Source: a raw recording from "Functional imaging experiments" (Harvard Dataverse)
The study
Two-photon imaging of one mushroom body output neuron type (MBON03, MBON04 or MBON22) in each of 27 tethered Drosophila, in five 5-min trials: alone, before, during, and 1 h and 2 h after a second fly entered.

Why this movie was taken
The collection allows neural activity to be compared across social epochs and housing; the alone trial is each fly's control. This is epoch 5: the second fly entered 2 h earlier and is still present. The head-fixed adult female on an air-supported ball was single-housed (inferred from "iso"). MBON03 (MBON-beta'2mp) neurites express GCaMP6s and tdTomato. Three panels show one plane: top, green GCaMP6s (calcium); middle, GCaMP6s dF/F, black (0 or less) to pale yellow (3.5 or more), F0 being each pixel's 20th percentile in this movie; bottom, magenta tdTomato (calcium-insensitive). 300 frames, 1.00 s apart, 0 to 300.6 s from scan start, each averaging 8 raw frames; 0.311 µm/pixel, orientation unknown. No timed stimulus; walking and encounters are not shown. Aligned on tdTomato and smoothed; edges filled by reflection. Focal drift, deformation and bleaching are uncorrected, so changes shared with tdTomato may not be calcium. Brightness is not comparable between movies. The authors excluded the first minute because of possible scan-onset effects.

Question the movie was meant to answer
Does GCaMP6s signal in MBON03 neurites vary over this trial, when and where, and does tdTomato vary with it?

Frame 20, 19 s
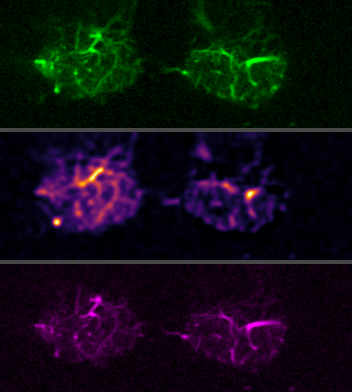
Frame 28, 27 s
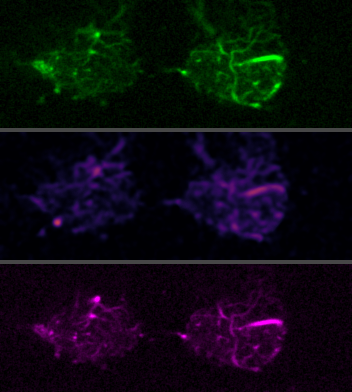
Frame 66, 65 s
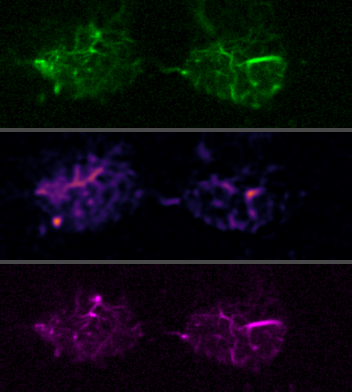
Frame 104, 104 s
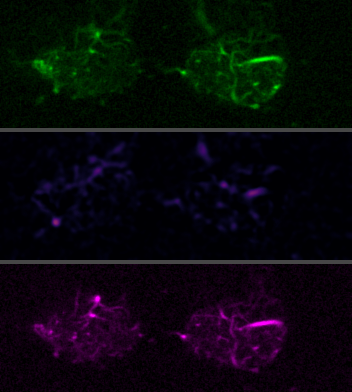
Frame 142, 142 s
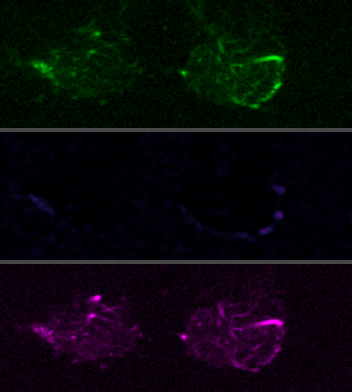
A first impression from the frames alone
Possible right-only activation at about 85 s that the notes missed. Seen: at 85 s dF/F is raised broadly across the right arbor, between branches as well as along the thick neurite, while the left arbor is nearly dark. At 76 and 93 s the right arbor shows only isolated spots, and at 112 s it is dimmer. tdTomato on the right looks similar in form and not obviously brighter. The notes call the right arbor almost unchanged here and describe only the focal shift at 84 s. Inference: calcium may have entered the right neuron alone just after a brain movement. That would mean the right neuron can be driven independently and is not just a weak follower of the left. A focal return to a brighter right-side plane is the main rival explanation.

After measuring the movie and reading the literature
Small right-sided calcium excess after brain movement
In one five-minute recording of one fly, the right one of two arbors of a paired memory-centre neuron type gave a calcium signal about 10-15% stronger than position-matched moments for a few seconds while the left one dimmed, but the rise began during a brain movement and its cause is untested.

The cause of this event cannot be tested: there is one imaging plane, one fly and no aligned walking or encounter record. What can be asked is whether the right arbor really brightened in calcium, and alone.

MBON-beta'2mp has one cell per hemisphere with an arbor in the opposite lobe (PMC4273437), so the two arbors are taken to be two neurons. In frames matched on right-side tdTomato, right green at frame 86 was 19% higher and red 1% higher; the ratio excess fell to 6% by frame 89, and covered fine branches, rim and thick neurite. Seventy-three of 77 blocks rose. In a focal-component regression the event (+0.083) exceeded 0 of 48 failures, that is, none of 48 other windows reached it, and an injected 13% rise was detected in 42 of 48. So a simple focal return is not the likely explanation.

Several measurements narrow the claim. The rise was already present in frames 83-85, during the displacement, and decayed through the stated window. Sixty-four to 69 of 77 blocks were also raised in frames 71-82, so only about 0.05-0.08 in log ratio is added to an existing swell. Displayed dF/F at frame 86 is equalled at 71, 73 and 92; frames at 76 and 93 s look spotty because they lie in other planes. And much of the contrast comes from the left, which fell from 1.02 to 0.86.

The account preferred, at about 45%, is a weak elevation at the movement that faded later on the right. The right half-falls later after 8 of 9 left peaks in this movie, but the exception is the nearest one (frame 92), and in the other movies this holds in 6 of 10, 6 of 8, 7 of 12 and 5 of 13. It is therefore a tendency of this trial, not a property of the cell. The shared left rise at 83-85 is very small. Independent right drive stays possible at about 25%. A clearer right-without-left episode is frames 234-241, which begins with a shared rise.

Processing could contribute. Each frame averages 8 raw frames, so a movement may blend planes; rigid alignment does not correct depth; smoothing spreads signal between branches; per-pixel F0 distorts the middle panel. The ratio on matched frames limits but does not remove these.

In 4 of 4 other movies of this fly the arbors correlate better (0.81-0.91 against 0.56). The source paper was not found (a check is the record only). The nearest functional result is in larvae with one-sided odour (PMC12889419); what is left as new is one weak spontaneous mismatch.

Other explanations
1. Independent drive to the right neuron, about 25%. For: two cells, one per hemisphere by published anatomy (PMC4273437); right goes up as left goes down; 0 of 48 null windows as large. Against: small, starts in the displacement, sits on an earlier right swell, not separable from slow decay.
2. Focal return or residual plane/background effect, about 20%. For: onset coincides with a focal jump, and matching is poorer there. Against: 86-88 match neighbours at r 0.98-0.99 with red x1.00-1.01; frame 76 matches 84-85 at r 0.972-0.977 yet has ratio 1.03 against 1.12-1.14; frames 102 and 295-297 are lower. One plane cannot exclude out-of-focus light that tdTomato does not show.
3. Slow right-side fluctuation, unrelated to the movement, about 10%. For: 64-69 of 77 blocks raised in frames 71-82. Against: step at frame 83.
4. Colour display/F0: explains why 76 and 93 s look spotty beside 85 s, since they lie in other planes; does not create the ratio rise.
5. Saturation: few green pixels (44, 41, 48 at frames 86, 87, 92), unlikely.

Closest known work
Nearest opened: PMC12889419, larval mushroom body: unilateral odour gives almost entirely ipsilateral Kenyon cell responses, symmetric input-neuron responses, and some output neurons keep stimulus side. Same: left and right output neurons can differ. Differs: larva, odour-evoked, unilateral stimulation. PMC4273437 (opened): anatomy of one MBON-beta'2mp per hemisphere with contralateral arbor; same cell type, no activity comparison. PMC4416108 (opened in part): odour imaging of M4/6 including this type, hemispheres treated as independent n where possible; no spontaneous left-right comparison in the passages read. PMC7582864: abstract only, social attraction and gamma lobe. Left as new: only a spontaneous left-right mismatch in adult MBON03, in one fly, not established as independent drive.

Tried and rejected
Whole-movie plane matching pulls in large events and bleaching, so local matches were used; it does recover the visible right events near 165 and 231-241. Focal regression with 2, 4 and 8 components gives the same sign in frames 83-89. Injection control, missing from the first draft, was run: 42 of 48 recovered, so 6 of 48 such rises would be missed. The slower-right-decay idea was tested on 52 left peaks in 5 movies: later right fall in 32, earlier in 12; strong only in this movie (8 of 9), and narrowed accordingly. The first dF/F decode failed and was redone.

